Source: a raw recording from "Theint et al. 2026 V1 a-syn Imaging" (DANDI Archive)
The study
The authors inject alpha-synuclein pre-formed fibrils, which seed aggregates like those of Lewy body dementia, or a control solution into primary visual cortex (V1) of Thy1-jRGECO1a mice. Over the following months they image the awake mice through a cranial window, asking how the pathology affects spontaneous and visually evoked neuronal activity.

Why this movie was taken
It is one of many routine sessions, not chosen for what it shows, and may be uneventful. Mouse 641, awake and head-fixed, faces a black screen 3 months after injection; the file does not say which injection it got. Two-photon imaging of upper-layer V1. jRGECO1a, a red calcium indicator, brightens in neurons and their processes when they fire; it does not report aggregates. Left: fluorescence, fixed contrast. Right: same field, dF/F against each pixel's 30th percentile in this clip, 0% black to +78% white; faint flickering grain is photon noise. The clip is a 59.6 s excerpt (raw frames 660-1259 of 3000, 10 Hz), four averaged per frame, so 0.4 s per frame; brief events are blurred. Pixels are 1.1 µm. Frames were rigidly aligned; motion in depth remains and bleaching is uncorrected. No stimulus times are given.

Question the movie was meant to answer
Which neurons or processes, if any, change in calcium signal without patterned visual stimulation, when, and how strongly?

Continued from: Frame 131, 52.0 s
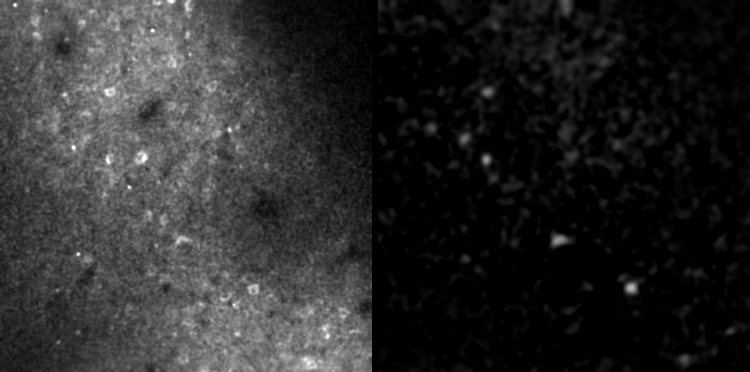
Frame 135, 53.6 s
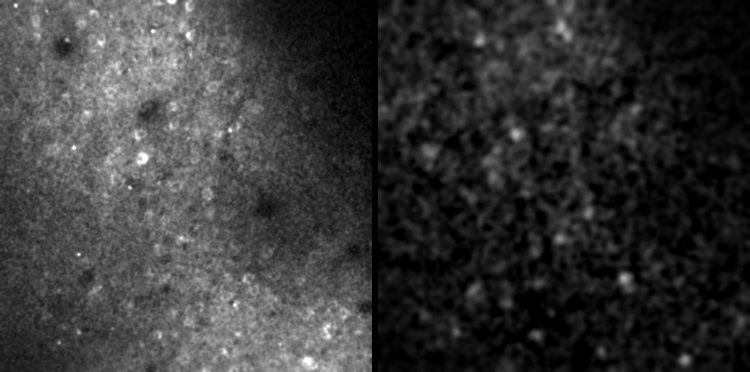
The co-activation at 52.0 s dissolves into calcium clearance, but one neuron near the bottom edge probably fires again. This soma peaked at 51.6 s and was weak at 52.0 s. It then jumps to about four-fifths of the display range at 52.4 s, stays strong at 52.8 s and falls to a moderate level by 53.2 s. Its body was already in view, and neuropil is below baseline at 52.4 s, so a second burst explains the jump better than a field-wide rise.

The branched structure above the lower region also strengthens at 52.4 s, then fades over the next two frames, as renewed spiking and clearance would produce. The soma left of the brightest cell declines gradually, while one just below it is moderately raised at 52.4 s and then weakens.

By 53.6 s neuropil is raised by about 7%, with a compact soma above the brightest cell, one at the top edge and another at the lower region's upper edge. Arousal-related input could contribute, and the brightest soma has filled in and other rings have changed, so a depth shift may too.

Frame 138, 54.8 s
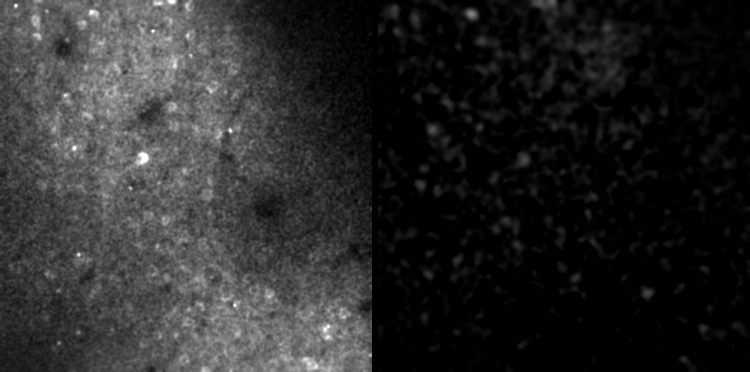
The network falls back toward quiet, with no strong burst. The compact soma above the brightest cell and the one at the lower region's upper edge are almost lost by 54.0 s, while a bottom-edge soma is weaker at 54.0 s and gone by 54.4 s. These losses all fit calcium clearance after a few spikes, which takes only a few tenths of a second with jRGECO1a in these mice; the slower bottom-edge fade may include a few further spikes.

Mid-field, one small source stays moderately raised from 53.6 to 54.0 s. Another nearby is moderately raised at 54.4 s and lost by 54.8 s, so a few spikes are possible. Several top-edge somata are moderately raised at 54.4 s, but only one there stands out at 54.8 s, so this is at most brief, weak recruitment.

Neuropil drops below baseline across most of the field at 54.8 s, with faint signal left in the upper half. Waning shared input could contribute. The brightest soma fills with a weak rise and its process reappears, so a depth shift may too, although the compact specks keep their brightness.

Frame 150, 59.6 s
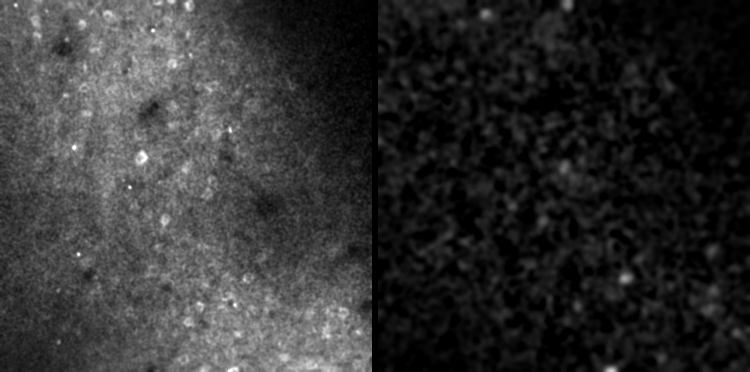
The network ends the clip as it began, firing sparsely in scattered cells with no sustained recruitment. At 56.0 s a soma at the upper edge of the lower bright region very probably fires a burst: it passes the display limit together with a strongly raised soma at the top edge, while another top-edge and another lower-region soma are moderately raised. By 56.4 s the first is still at about 70% and the top-edge partner is nearly lost; a bottom-edge soma and a small mid-field source are weakly to moderately raised.

All are lost by 57.2 s, when neuropil sinks to about 8% below its usual level. The compact specks keep their brightness, so a drop in ongoing input fits better than movement. At 57.6 s neuropil recovers and the same lower soma rises again to about three-quarters of the display range, with one top-edge soma moderate as at 56.0 s. This probably means a second burst, since the earlier signal had cleared. By 58.0 s a flank soma is weakly raised with its ring visible, and the field is nearly silent again at 58.8–59.2 s.

At 59.6 s neuropil is weakly raised, with a soma at the bottom edge strongest, one at the lower region's upper edge moderate and two at the top edge weaker. Arousal-related input could recruit them, but the brightest soma turns ring-shaped, so a depth shift is possible, and the clip ends before any decay could separate these.

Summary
Upper-layer V1 pyramidal neurons receive recurrent, thalamic and arousal-related input even without patterned stimulation. When they spike, calcium enters quickly and jRGECO1a brightens, then dims with a half-decay under 0.2 s in these mice [PMC6181368]. Here most somata stayed near baseline while a few fired brief bursts. The soma beside the vessel gap surged at 8.4–8.8 s and was near baseline by 9.6 s. One soma in the lower bright region fired again and again (1.6, 5.6, 16.4, 39.2–41.6, 49.2–49.6 and 51.6 s), several times together with the same top-edge soma. A soma above the lower region fired at 26.8–27.2 s. The broadest event ran from 38.8 to 40.4 s: neuropil rose 9–15%, seven to twelve somata at a time stood out, and a far-edge neuron stayed above the display limit from 38.8 to 40.0 s. The deepest lull followed at 42.4–42.8 s. A smaller co-activation came at 51.6 s. Neuropil repeatedly rose and sank by about 10%. In most lulls compact specks, which should not follow calcium, kept their brightness, so changing input probably explains much of this; movement clearly accompanied the 38.8–40.4 s event.

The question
The movie answers this largely for strong events. Individual pyramidal neurons clearly change calcium signal without patterned stimulation. The best evidence is at 1.6, 5.6, 8.4–8.8, 16.4, 26.8–27.2, 29.2, 38.4–41.6, 49.2–49.6, 51.6 and 56.0 s, where somata reached or passed roughly +75–78% dF/F, often with rings visible before or after. Display saturation hides their true peaks. Many moderate signals, such as the soma at 34.8 s and the rises at 59.6 s, cannot be separated from focal change. Processes brightened less securely, at 5.6 and 38.8 s; the pair at 0.0 s gains support because its main structure returned with the same process at 51.6–52.4 s. Spike counts, triggers and any effect of synuclein pathology cannot be read from this clip.

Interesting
1. The lower-region soma and a top-edge soma about 320 µm away formed a recurring pair: on all four occasions when the top-edge cell saturated (5.6, 16.4, 40.4, 51.6 s), the lower one did too, and a bottom-edge soma joined them at 40.4 and 51.6 s. Their correlation survives removal of the field-wide signal and exceeds every time-shifted comparison. This could be a spontaneous ensemble, as known from mouse visual cortex [PMC8376248], or shared arousal input. Confidence is moderate. Other recordings of this field in darkness, with running and pupil records, would test it.

2. The soma left of the brightest cell was raised repeatedly from 40.4 to 48.4 s, vanishing at 42.8 s and returning. Slow clearance is unlikely with this indicator, so recurring bursts are likelier, but the focal plane also changed after 38.4 s. Confidence is moderate to low. Volumetric imaging or targeted electrical recording would separate these.

3. The brightest soma never showed a strong transient, rising by at most about a third, and by about as little in another recording of the same field with drifting gratings. It dimmed with the rest of the field in the lulls. It may have high resting calcium, high expression or poor health. Its persistent brightness is certain, its cause is not. Calcium-lifetime imaging, a calcium-insensitive co-label, and later histology including phosphorylated synuclein would help.

4. Some neurons fired strongly while neuropil was low (17.2, 24.8, 27.2 s), whereas the largest group fired when it was high. Single-cell firing therefore looks only loosely tied to population activity. Confidence is moderate; motion-corrected correlations against shuffled data would test it.

